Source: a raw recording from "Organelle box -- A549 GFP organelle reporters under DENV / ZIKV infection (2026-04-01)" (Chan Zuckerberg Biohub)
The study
Live A549 human lung adenocarcinoma cells, each well carrying one GFP-tagged organelle marker (SEC61B, TOMM20, EEA1 or CLTA), were imaged in 3D every 6 h, uninfected or after dengue or Zika virus was added, with two replicate wells per condition for each marker.

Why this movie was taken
It is one of 17 dengue fields with the EEA1 marker (this one from well C3), part of a systematic collection comparing organelles and cell shape across infection conditions; it was not chosen for any event. Left: GFP-EEA1, a marker for early endosomes, as a maximum projection that may not span the whole cell depth, gamma 0.7, brightest parts may saturate. Right: label-free phase, a single plane, reconstructed from brightfield. Spinning-disk confocal, 0.352 µm per pixel. Only 4 frames, at 0, 6, 12 and 18 h after the first frame; filming began a few hours after virus was added, exact delay and dose not given. No channel shows which cells are infected. Cells may move, divide or detach unseen between frames. Bleaching, drift and focus are uncorrected.

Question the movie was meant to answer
In a well given dengue virus, do the number, brightness or distribution of EEA1 spots, or the shape and number of the cells, change over 18 h, or stay the same?

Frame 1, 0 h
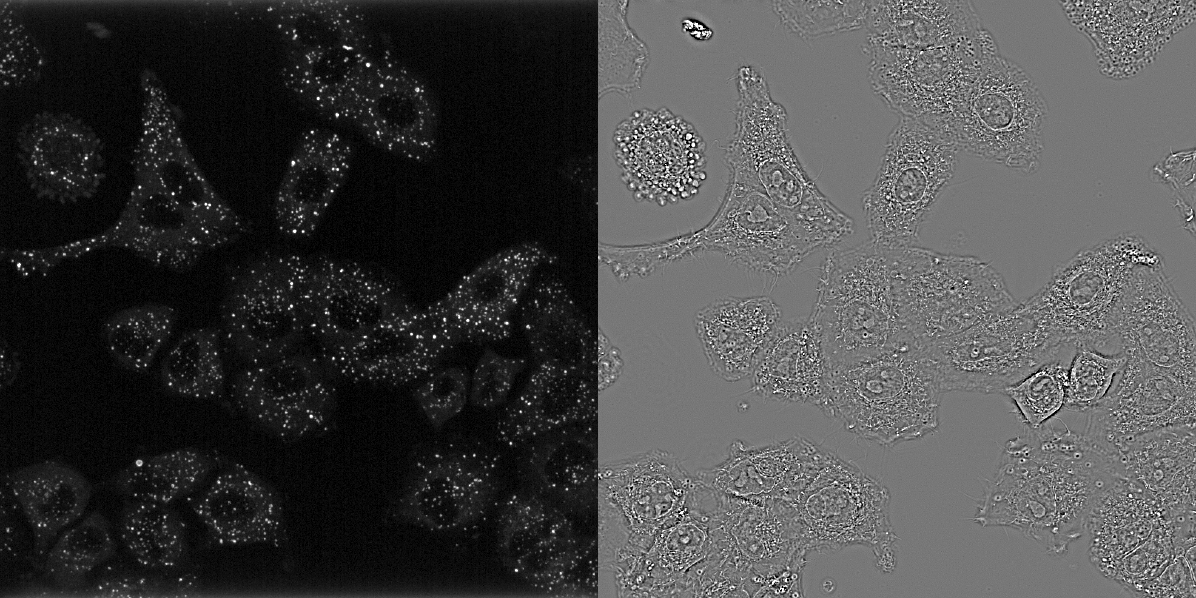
These A549 lung epithelial cells continually take in membrane and cargo, which pass through early endosomes for recycling or degradation. EEA1 moves between the cytosol and these endosomes, where Rab5 and the lipid PI3P recruit it and it tethers vesicles before fusion. Each GFP-EEA1 spot is therefore an endosome or an unresolved cluster, and the haze between spots is probably mostly cytosolic EEA1. In other work, dengue usually enters by clathrin-mediated endocytosis, passes through early endosomes, fuses within minutes, mainly from late endosomes (PMC2592694), and replicates on ER membranes. The experiment asks whether infection later disturbs this endosomal population or the cells.

Virus was added hours ago, so this is not a pre-infection baseline, and infected cells cannot be identified. Most cells look healthy, spread in loose islands with clear nuclei and nucleoli. Their endosomes are many, small and scattered through the cytoplasm, reaching into the long process of a stretched body that holds two nuclei (one binucleate cell or two closely joined), with no consistent collapse toward the nucleus. Spot number and brightness already vary between neighbours; one cell in the lower-left group carries a single bright EEA1 ring about 2.4 µm across at its edge, probably a swollen endosome. One isolated cell is rounded and ringed by blebs, yet keeps EEA1 spots inside; it may be dying, or blebbing during division or detachment. Two small, compact neighbours could be recent daughters, but no division was seen. Each has few spots, though no fewer for its area than the field as a whole.

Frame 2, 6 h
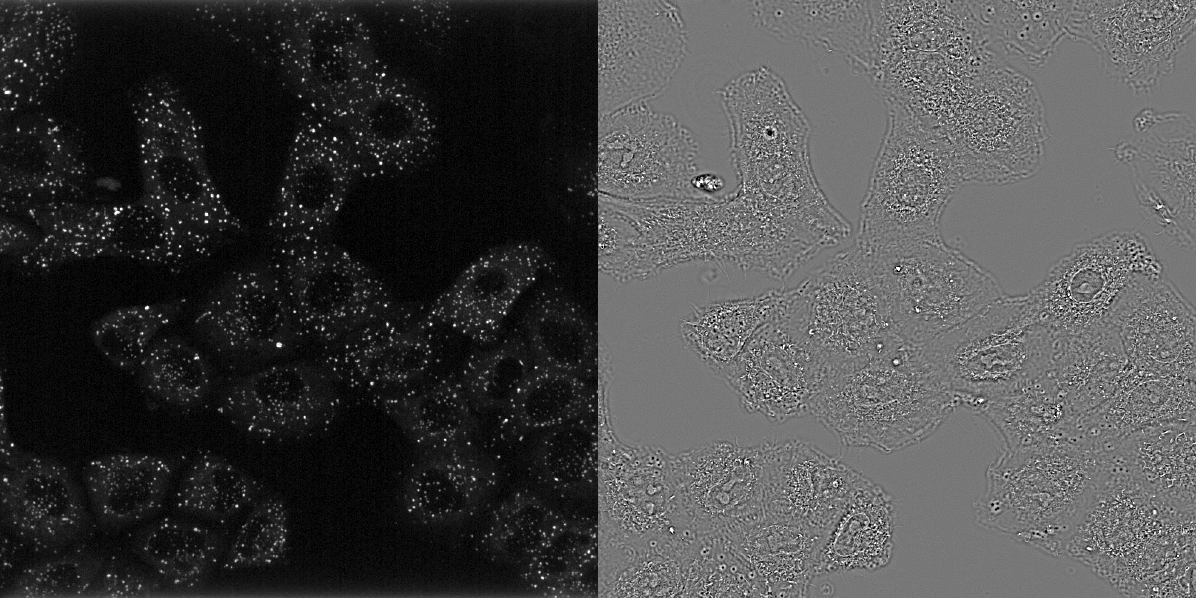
The A549 cells keep crawling, spreading and remaking contacts, while their early endosomes remain abundant. EEA1 still forms many separate spots across the cytoplasm, as dense for the cell area as at 0 h, so its recruitment to membranes continues. A few cells gather spots beside the nucleus, but others hold them near an edge, with no common collapse or loss.

The two compact neighbours have flattened into the right-hand island and carry distinct endosomes, which fits recent daughters respreading, though recovery from temporary rounding would look similar. The blebbing cell is no longer rounded where it was. A spread cell lies nearby, but respreading, detachment and replacement by a neighbour cannot be told apart at this interval. The stretched body has broadened and its thin process has filled out; its two nuclei now lie about 23 µm apart instead of 12 µm, one of them toward the former process, as if two joined cells were moving apart. The gap below the upper group has closed.

The ring-like EEA1 structure at a lower-left cell's edge is not seen there now; the central cell holds one large, bright spot, just under 2 µm across. It coincides with a dense granule in phase, so it may be an enlarged or cargo-filled endosome, or the granule's own fluorescence. Such isolated cases do not indicate a dengue effect.

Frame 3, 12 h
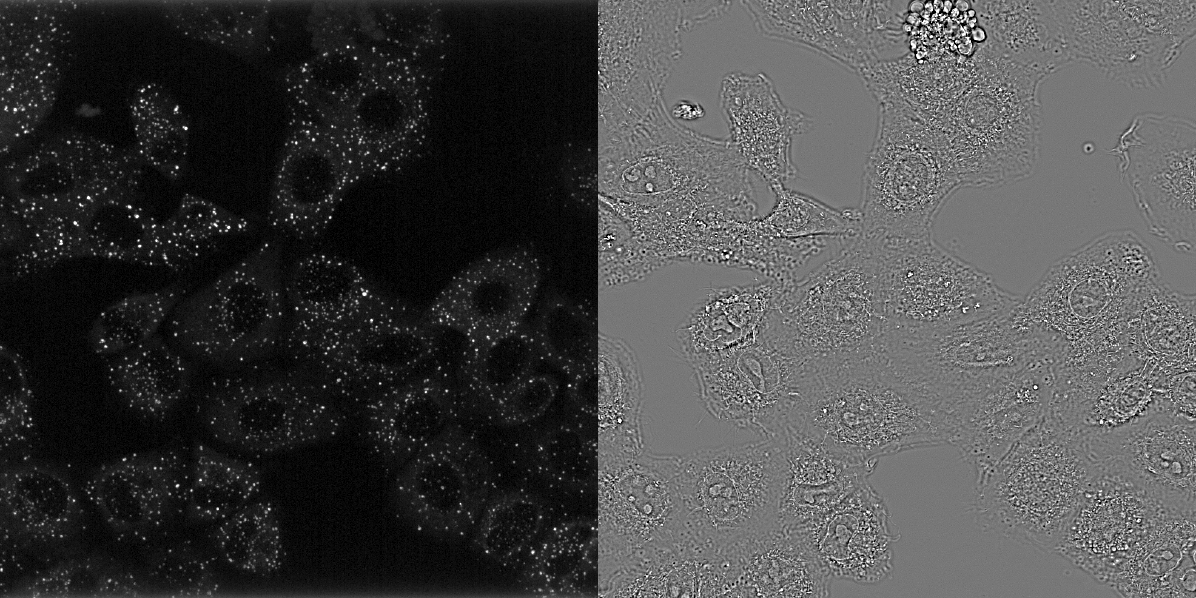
The cells keep dividing or reshaping while early endosome identity is maintained: EEA1 remains on many separate endosomes across the field, with no shared loss, swelling or collapse toward the nucleus.

The two-nucleus body in the upper-left group has been remodelled. Its lower nucleus remains in a broad cell, while the place of its upper nucleus is taken by two smaller cells joined by a narrow neck, each with its own smaller dark, nucleus-like area and EEA1 spots. They are probably daughters of the upper nucleus's cell that shared its endosomes, although mitosis was not seen and a migrating neighbour could have contributed. In the right-hand island, a newly compact cell is linked across a gap to its neighbour by a short strand of about 6 µm, probably the intercellular bridge of another recent division, though a retraction fibre would look similar.

At the top, where cells were spread at 6 h, a cell has become a tight ball of blebs with diffuse EEA1 signal and few distinct spots. This fits apoptosis, but its infection status is unknown and one such cell does not implicate dengue.

In the central cell that held the large spot, that spot is gone. Its smaller endosomes now mostly surround the nucleus and are as numerous there as before, with no rise in diffuse EEA1, so they have been redistributed rather than lost. Neighbours have not followed, so this looks like cell-to-cell variation.

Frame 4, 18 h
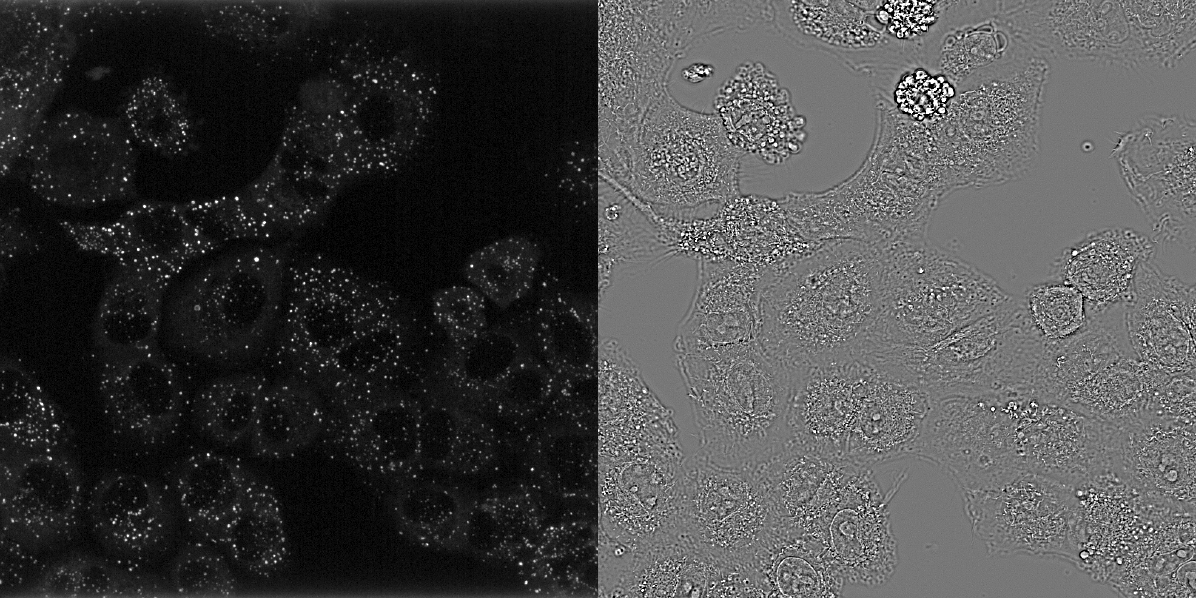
The A549 cells are still proliferating and rearranging, and EEA1 stays on many separate endosomes in nearly all of them. Spots per cell area are about a tenth lower than at 12 h, a small drop that spreading, focus or bleaching could produce, and no swelling or collapse toward the nucleus is shared. Below the central cell, one broad cell has been replaced by two side by side, each with a nucleus and scattered endosomes. In the right-hand island, two small, compact cells occupy the place of one larger cell and share its diffuse EEA1 level, which is well above that of most neighbours. Both pairs are probably new daughters, though no mitosis was seen.

Of the 12 h pair joined by a neck, the upper cell now appears rounded, blebbed and isolated but keeps its EEA1 spots, so it may be dying or detaching. Two tightly blebbed balls with few distinct EEA1 spots lie near the top instead of one, suggesting another death or a corpse that drifted in. Beside them a third cell has shrunk and bears clear blisters at its edge, so it may also be failing.

The central cell shows a hollow EEA1 ring about 2 µm across, probably a swollen endosome, plus one large spot, while the endosomes around its nucleus are fewer and dimmer than at 12 h; the neighbour beside it shows no such decline. Nearby, the lower part of the upper-left group has narrowed into a granular strip with two nucleus-sized dark areas and crowded, bright endosomes. Without an infection marker, neither these differences nor the deaths can be assigned to dengue.

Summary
A549 cells sort internalised membrane and cargo through early endosomes, where EEA1 is recruited by Rab5 and PI3P and tethers vesicles before they fuse. At 0 h, some hours after virus was added, most cells were spread in loose islands with many small, scattered EEA1 endosomes. One isolated cell was rounded and blebbed. By 6 h the islands had rearranged, two compact neighbours had flattened, and the two nuclei of a stretched body had moved apart, while endosomes remained abundant. By 12 h the part of that body around one nucleus had given way to a probable daughter pair, another compact cell was linked to its neighbour by a probable division bridge, and a tightly blebbed, probably apoptotic cell lay at the top. By 18 h two more probable daughter pairs had appeared, alongside two blebbed balls, a shrunken blistered cell and another rounded, blebbed cell. Nearly all the spread cells still carried many separate endosomes, so EEA1 recruitment continued as the cells moved, changed contacts and probably divided. Endosome position and brightness varied between cells, and individual cells changed over time, but no large shift was shared by the population.

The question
Partly answered. The EEA1 endosomes show no field-wide loss, swelling or collapse toward the nucleus. Spots per cell area stay level to 12 h (about 64 per 1000 µm²) and then fall about 10%, to 58, while median spot brightness ends about 7% lower than at 0 h; total spots rise because cells cover more of the field (59% to 75%). Over 18 h, a second field of the same well falls by a similar amount (11–17% depending on threshold), but a field from the other dengue well rises by 11–14%, and three uninfected fields rise by 6–27%. The small decline is therefore particular to this well so far; the two dengue wells disagree, fields of one well may overlap, and focus, bleaching and cell height also affect the count, so it cannot be called a dengue effect.

Cell shape and arrangement do change: probable daughter pairs appear at 12 and 18 h, and blebbed cells are seen at 0, 12 and 18 h. Spreading over the field also occurs in the uninfected wells, and so does blebbing at 0 h. Overall cell number cannot be settled, since cells cross the field edges. With no infection marker or pre-infection frame, the movie cannot say whether dengue caused or prevented anything.

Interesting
1. The central cell holds one large EEA1 spot at 6 h, endosomes gathered round the nucleus at 12 h, and a hollow ring, a large spot and fewer, dimmer small endosomes at 18 h. Small endosomes may be fusing into a few large ones; diffuse EEA1 does not rise, so release from membranes is not supported. Confidence is low, since cell identity between frames is inferred and the 6 h spot overlies a dense granule that may fluoresce itself. Frequent 3D imaging with a PI3P probe, followed by dengue antigen staining of the same cell, would test this.

2. Blebbed cells differ: those at 0 and 18 h on the left keep EEA1 spots, whereas the tight balls at 12 and 18 h show mainly diffuse signal. The first kind also occurs at 0 h in uninfected fields, and in one of them a spread cell lies in its place by 6 h, so it may be reversible; no tight ball lacking spots was noticed in three uninfected fields, too few to show a difference. Confidence is moderate for the difference, low for its cause. Annexin V, caspase and membrane-integrity dyes would separate these.

3. Compact probable daughters have as many EEA1 spots for their area as other cells, although those in the bridged cell at 12 h are mostly dim. Endosomes may be shared out at division with their EEA1 largely in place or restored before the cells respread. Confidence is low; imaging every few minutes with a chromatin marker would test it.

